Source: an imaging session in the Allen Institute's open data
# One flash, two volleys: the visual cortex of a still mouse fires again after the picture has gone

In this mouse, primary visual cortex answered a quarter-second picture twice. The first volley peaked just after the picture ended. Activity then collapsed at every depth. About 320 ms after the screen had gone blank, half of the neurons took part in a second volley. This rebound was strongest in a still animal, and running all but abolished it. It looks like an echo, but it did not repeat the picture's pattern of active cells.

Both volleys appeared first in one thin band of cortex, which also held most of the cells that signal a picture's disappearance. The cells above that band were slow, and repeating a picture stripped away the early part of their response. That early activity therefore marked whether the picture had changed, even after the mouse had given up reporting changes.

## The circuit and the experiment

Primary visual cortex receives the eye's signals through the thalamus. From other work, thalamic axons end most densely in layer 4 and also reach deeper cells. Layer 4 drives layers 2 and 3 above it, and layer 5 below sends output to the rest of the brain.

The mouse, a six-month-old female, expressed the fast calcium indicator jGCaMP8s in neuronal cell bodies. The label is not specific to a cell type, so excitatory and inhibitory neurons are mixed. Eight planes, each 400 µm wide, were imaged 10.7 times a second at nominal depths of 40 to 306 µm. They held 3,369 neurons. Activity is given as the percentage change in fluorescence (ΔF/F). "Half-rise" is the time a response takes to reach half its peak. Thousands of flashes, each sampled at a slightly different moment, resolve average timing much more finely than one imaging frame. Absolute times may be off by about 20 ms.

The mouse was in training on a change-detection task with natural images (described by Garrett and colleagues, 2020). One of eight images flashed for 250 ms every 750 ms, and licking when the image changed earned water. The hour held 4,806 flashes, with none omitted, and 303 changes, 20 of which came with free water and were not scored. Grey screen came before and after, and a short film closed the session.

The mouse performed modestly and then stopped. For 35 minutes it caught 56 of 149 changes (38%), while licking to 8% of comparable repeats. Afterwards it caught 3 of 134. It sat still for about half of all flashes and did nearly all its running late in the hour.

The cortex distinguished the pictures well, as expected. About 90% of cells differed across the eight images by more than in any time-shifted control. The population named the changed image correctly on 99% of late trials, using a readout learned only from early ones.

## 1. A thin band of cells marks both the start and the end of each picture

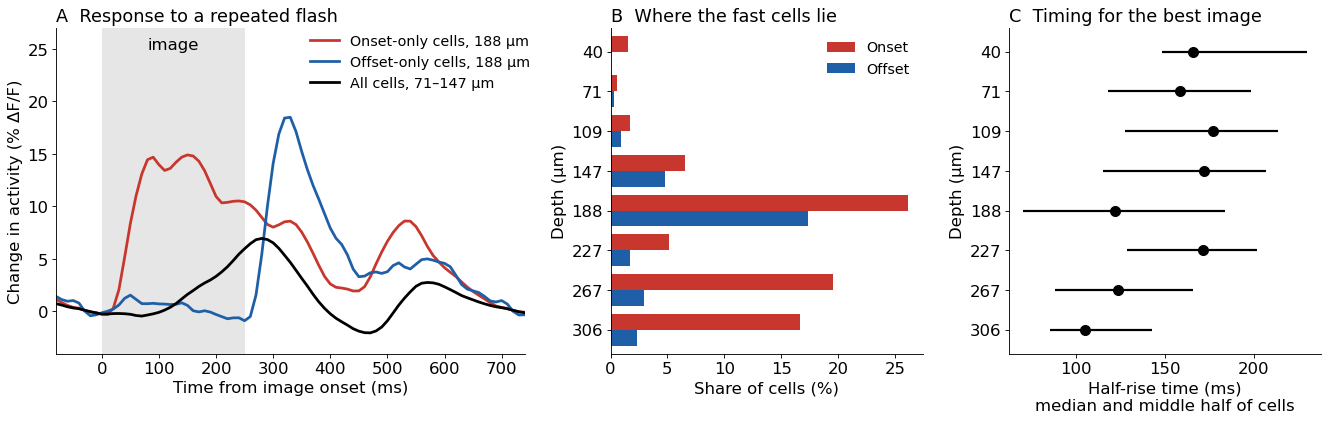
Fast responses to repeated images were concentrated at 188 µm. There, 26% of cells were onset cells, which reliably rose by at least 5% ΔF/F within 100 ms of the image appearing. Another, partly overlapping, 17% were offset cells, which jumped by as much when it vanished. Both groups reached half-rise about 40 to 45 ms after their edge of the flash. Of the 612 cells in this plane, 40 did both.

The band was narrow. Onset cells made up only 7% of the plane just above and 5% of the plane just below. Offset cells were still more confined: 106 of all 166 lay at this one depth, spread across the whole field. Light leaking from the screen cannot explain them. The steps occurred in cell bodies and were nearly absent from the surrounding mesh of fibres, the neuropil.

A second fast zone lay at 267 to 306 µm, where 18% of cells were onset cells but only 3% were offset cells. Its onset cells were later, with a half-rise near 70 ms, and their share depended on state: 26% in stillness and 9% during movement. The share at 188 µm stayed near a quarter in both.

Between the two zones sat a slow sheet. For each cell's best image, median half-rise was 122 ms at 188 µm, 172 ms at 227 µm, and 124 and 105 ms in the two deepest planes. The upper cells, at 71 to 147 µm, took 169 ms. A cell's timing was a stable trait, correlating at 0.91 between halves of the trials.

The probable cause is direct thalamic input to the fast zones, with the slow cells waiting on activity relayed within cortex. Cell bodies were small and crowded from 109 to 227 µm (about 10.6 µm across) and larger and sparser in the deepest planes (about 12.5 µm). Timing and size together suggest layer 4 above layer 5. The assignment is a guess, because 188 µm is much shallower than layer 4 usually lies, and no histology was available.

## 2. A pause follows every picture, and in stillness a rebound follows the pause

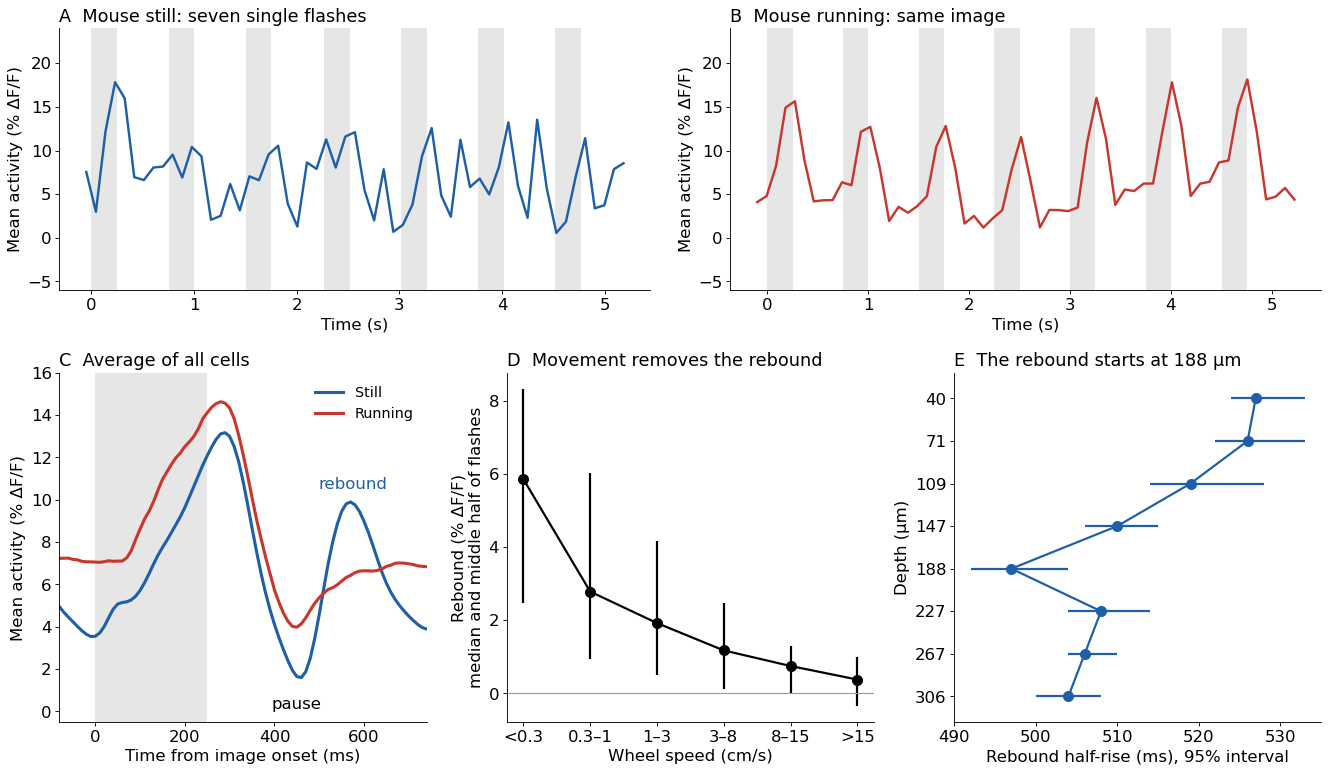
In the still mouse, mean activity peaked at 13.2% ΔF/F, 290 ms after image onset. It fell to 1.6% at 460 ms and climbed back to 9.9% at 570 ms, with nothing on the screen. Fading calcium could explain the fall, but not a second rise. That rise was significant in 53% of cells, ranging from about a quarter in the top two planes to 69% in the deepest. It followed all eight images and is visible on single flashes.

The rebound shrank steadily with movement. Measured as the height of the second peak above the dips on either side, it averaged 5.5% ΔF/F over 2,332 still flashes and 0.5% over 348 running flashes. Even shuffling at 1 to 3 cm/s halved it. Across flashes it correlated with wheel speed at −0.50, whereas time-shifted controls stayed within about ±0.1. Drift is not the cause, since the last quarter of the hour alone gave 4.9% when still and 0.5% when running. The rebound was also present in uncorrected fluorescence.

Stillness bunched activity together rather than adding to it. The second peak stood only about 3% ΔF/F above the running level, and the dips around it were deeper. Over the last 250 ms before the next flash, mean activity was 6.5% in stillness and 6.9% in running.

The rebound returned within 1.5 seconds of a brief fidget, but more slowly after a run. Late in the session it measured 3.2% in the first 6 seconds after running, against 5.4% after 15 seconds or more. It was not a sign of lost interest, being somewhat larger while the mouse was working (6.3%) than after it quit (4.9%).

The pause survived running. Activity in the running mouse dropped from about 7% before the flash to 4% in the pause, then recovered without overshooting. Firing inferred from the calcium signal fell to 16% of its grey-screen level in stillness and 23% in running. Those two figures may overstate the silence, because fluorescence in the pause was barely below its grey-screen level unless slow baseline shifts were removed.

The dips on either side of the rebound lie about 280 ms apart, which would match one cycle of a rhythm near 3.6 Hz. Other studies describe visually evoked oscillations of 3 to 5 Hz in mouse visual cortex (Einstein and colleagues, 2017), and tie such rhythms to the thalamocortical loop and to waking state (Nestvogel and McCormick, 2022). Familiar stimuli evoke a similar 5 Hz rhythm (Gao, Lim and Chubykin, 2021). The rebound may be one beat of this kind, cut short by the next flash. Gao and colleagues note that their rhythm is also larger in immobile mice, although it stays strong during movement.

A plausible mechanism is that inhibition during the pause primes thalamic cells to fire a burst on release. Movement would depolarise those cells and prevent the burst. The thalamus was not recorded, so this remains a hypothesis.

## 3. The rebound starts in the fast band but does not replay the picture

The rebound reached half-rise first at 188 µm, 497 ms after image onset. It followed at 510 ms at 147 µm, 519 ms at 109 µm and 526 ms at 71 µm. The full lag was 29 ms (95% interval 22 to 35). The deeper planes followed the fast band by only 7 to 11 ms, a less certain gap. The planes at 188 and 147 µm were imaged simultaneously and still differed by about 12 ms, so scanning order is not the cause. Activity may travel upward, or the upper cells may simply recover later or have slower calcium signals.

A replay would bring back the cells that the picture had just driven. That did not happen. Among 1,826 well-driven cells, the best image evoked 34% ΔF/F on held-out flashes, and the other images 7%. The rebounds that followed, riding on the first volley's fading calcium, were almost equal at 7.7% and 6.9%. The image-specific pattern of the rebound correlated at less than 0.1 with that of the first volley.

The rebound did have an image-specific pattern of its own, which repeated between halves of the trials at a correlation of 0.62. Which cells rebounded strongly was more stable still (0.98). For 146 cells, or 4%, the rebound clearly exceeded their average response to the images. These made up 5 to 6% of upper cells and only 1 to 2% of the deepest.

A volley that starts in the presumed input band and largely ignores a cell's image preference would fit a thalamic source, or a late signal from the retina after the picture vanishes. It had no evident cost. A larger rebound did not reduce activity during the next flash (correlation 0.01), and it did not foretell a missed change. Einstein and colleagues reported weaker responses during such oscillations, but here the rebound had subsided before the next picture arrived.

## 4. Repetition removes the early part of the upper layers' response

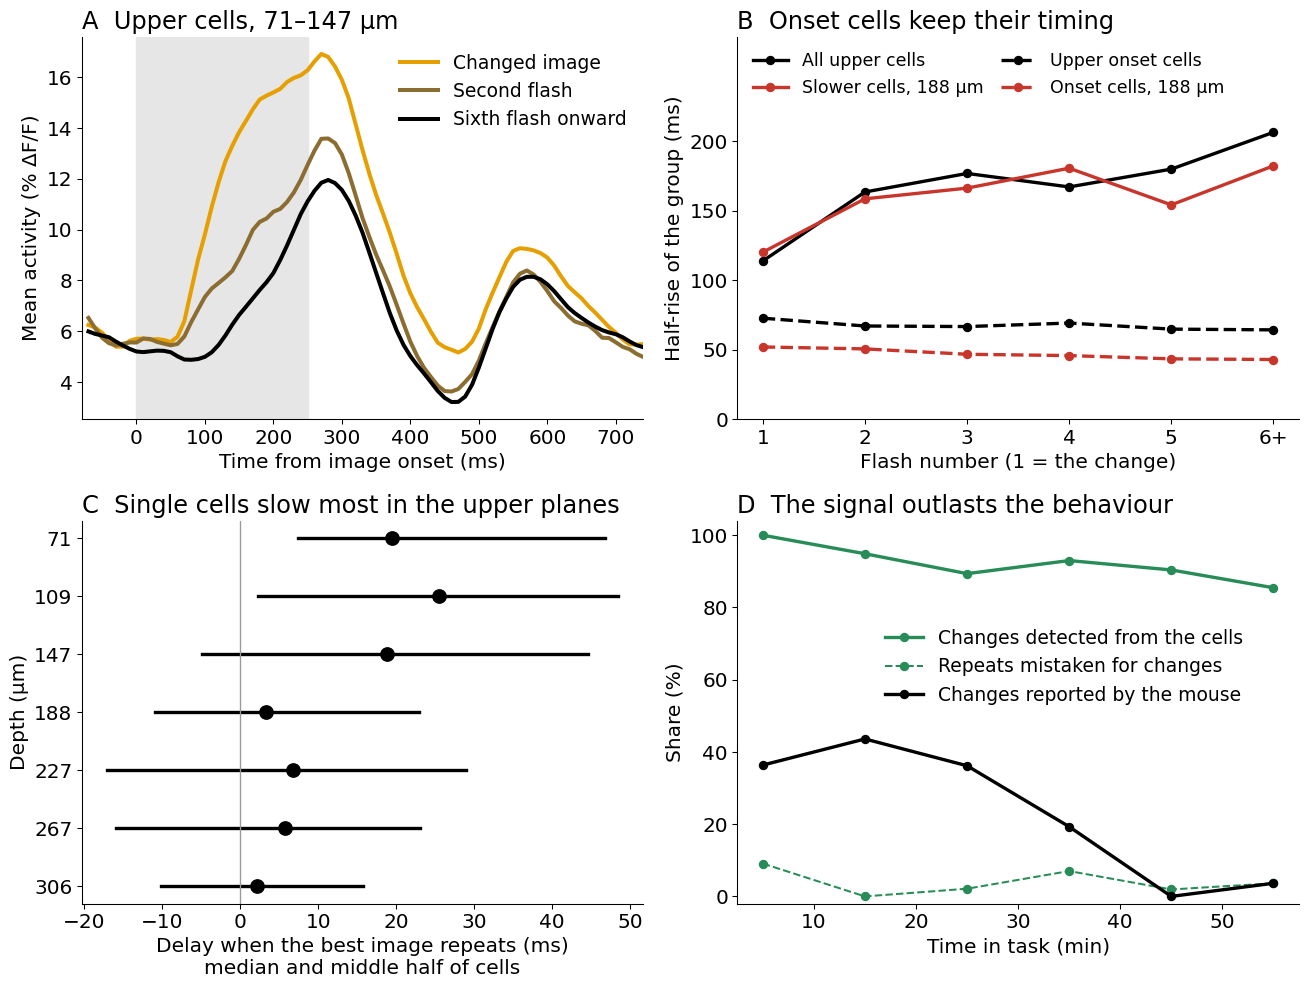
Responses to repeated images are known to shrink. Here they also changed shape. The upper population reached half-rise 114 ms after a changed image. On the next flash it took 163 ms, and from the sixth flash onward 208 ms, a shift of about 94 ms (95% interval 87 to 101). The peak, however, stayed at 270 to 280 ms. Repetition nearly erased the population's rise during the first 150 ms but only halved the later part. Overall it removed 64% of the upper cells' response, against 43% at 188 µm, 56% at 227 µm and 41% in the deepest planes.

The onset cells at 188 µm kept their timing, taking 52 ms for changes and 44 ms for repeats. This was not peculiar to their depth. The few upper onset cells also kept theirs, while the slower cells at 188 µm shifted as a group from 120 to 182 ms. The two deepest planes shifted by about 30 ms.

Single cells were delayed much less than the population. Among 473 strongly driven upper cells, 75% answered their best image later when it was repeated, by a median of 22 ms. At 188 µm and below, the median delay was only 2 to 7 ms. The rest of the population shift probably reflects the loss of weak, early responses to other images. Licking does not cause the effect, which was just as large after the mouse quit. The rebound is not needed either, since the upper half-rise still shifted from 122 to 191 ms while the mouse was moving.

The earliest input therefore seems to arrive on time, somewhat weakened, but no longer recruits the upper cells promptly. Depression of the synapses from layer 4 to layers 2 and 3 would do this, as would stronger early inhibition or simply a weaker input. This session cannot separate them.

## 5. The change signal outlasts the mouse's interest

Activity in the first 320 ms, before the typical lick at 430 ms, separated a changed image from the preceding repeat with 93% accuracy on held-out trials. The cells flagged 98% of the changes the mouse caught and 94% of those it missed while still working. They flagged 89% of those it ignored after quitting, while mistaking about 6% of repeats for changes. A readout learned during the working period scored 90% afterwards.

While the mouse was working, caught and missed changes evoked similar mean responses: 8.3% and 7.7% ΔF/F (p = 0.29, comparing like images). Fidgeting went with some misses. The mouse caught 5 of 28 changes that followed wheel movement above 1 cm/s, against 51 of the other 121 (p = 0.02), but it was motionless before most misses. It also neglected two images, catching each only 2 times in 19, although the cells flagged about 90% of changes to them.

The cortical response to changes was 15% smaller after the mouse quit, which could reflect motivation, elapsed time or an 8% dimming of overall fluorescence. That is slight beside a fall in success from 38% to 2%. At this stage of training, performance was probably limited by motivation and by the circuits that turn a visual signal into a lick. The visual signal itself is what adaptation would supply, and it need not have been learned.

## 6. Movement favours the deepest cells and the very top

Movement went with higher activity in 34% of cells and lower activity in 18%, judged against time-shifted controls. The balance reversed with depth. At 71 µm, 16% of cells rose and 30% fell. At 306 µm, 56% rose and 10% fell. The 66 scattered cells at 40 µm, probably in or near layer 1, broke the trend, with 44% rising. A cell's relation to movement largely carried over to the grey screen (correlation 0.61 across cells), so it did not require pictures.

The fast onset response hardly noticed. It was 11.4% ΔF/F during running and 11.8% during stillness in the same part of the session. Movement thus left the arrival of the picture intact while changing the background activity and the aftermath. Neuromodulators acting differently on each layer are a likely cause, although brain motion could contribute in individual cells.

No pupil or eye measurements were available. The activity of 91 strongly movement-linked cells offers a rough, untested substitute for arousal. When these cells were most active in a motionless mouse, the rebound in the other cells was smaller, at 4.9% against 6.1%. Arousal may therefore damp the rebound even without movement.

## 7. Three unusual cells

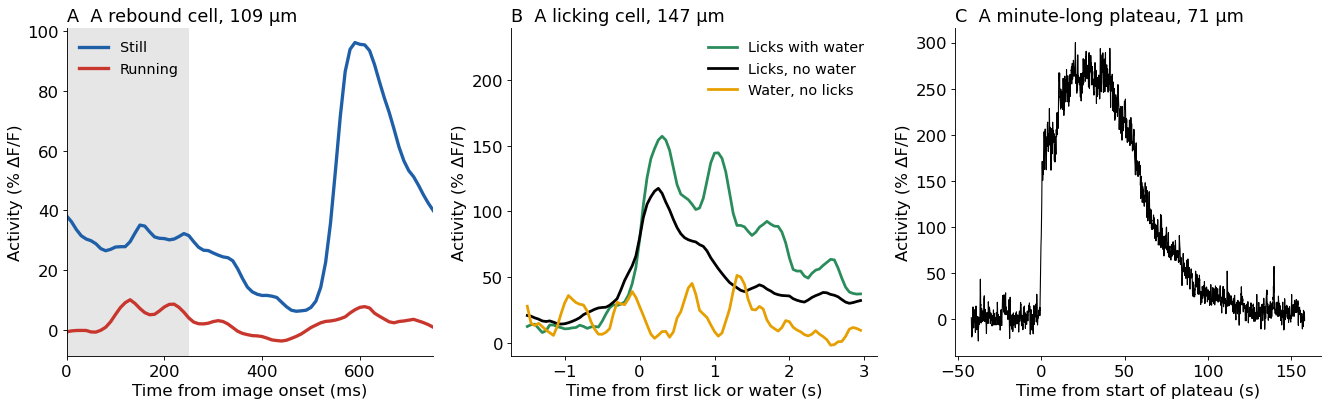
One cell at 109 µm was an extreme rebound cell. In stillness it peaked at 96% ΔF/F, 590 ms after image onset, about three times its level during the picture. It rebounded after all eight images. Shuffling cut the peak to about 40%. During running it stayed near 5% at that moment, and on the long grey screens near 3%. It may have intrinsic currents that make it fire on release from inhibition.

One cell at 147 µm followed licking. It rose by 115% ΔF/F at the start of 64 rewarded lick bouts, and by 76% at 196 unrewarded bouts. It showed only its usual flash-locked ripple on 12 occasions when free water arrived and the mouse did not lick. Its neuropil stayed flat, and the next strongest such cell gave less than half its response. It therefore tracked the act more than the water. It may receive motor input, or respond to an eye or face movement that accompanies licking.

One cell at 71 µm, quiet for most of the session, abruptly entered a plateau during the final grey screen. It reached about 280% ΔF/F, stayed above half that level for 60 seconds, and then recovered. The surrounding tissue did not join in. No other cell stayed above 100% for even half as long. Prolonged firing, release from internal calcium stores and passing injury are all possible causes.

## What this session does and does not show

In one column of one mouse, the half second after a picture was a structured sequence that depended on movement. It comprised an offset signal in a thin band, a general pause, and a rebound that came latest near the surface. The layer names and the thalamic origin are inferences. Flash length never varied, so the rebound could be timed from either the start or the end of the picture. Without eye tracking, a stereotyped eye movement cannot be strictly excluded as its trigger. Whether it grows as the images become familiar, as other work would predict, can only be learned by following the same cortex across training.

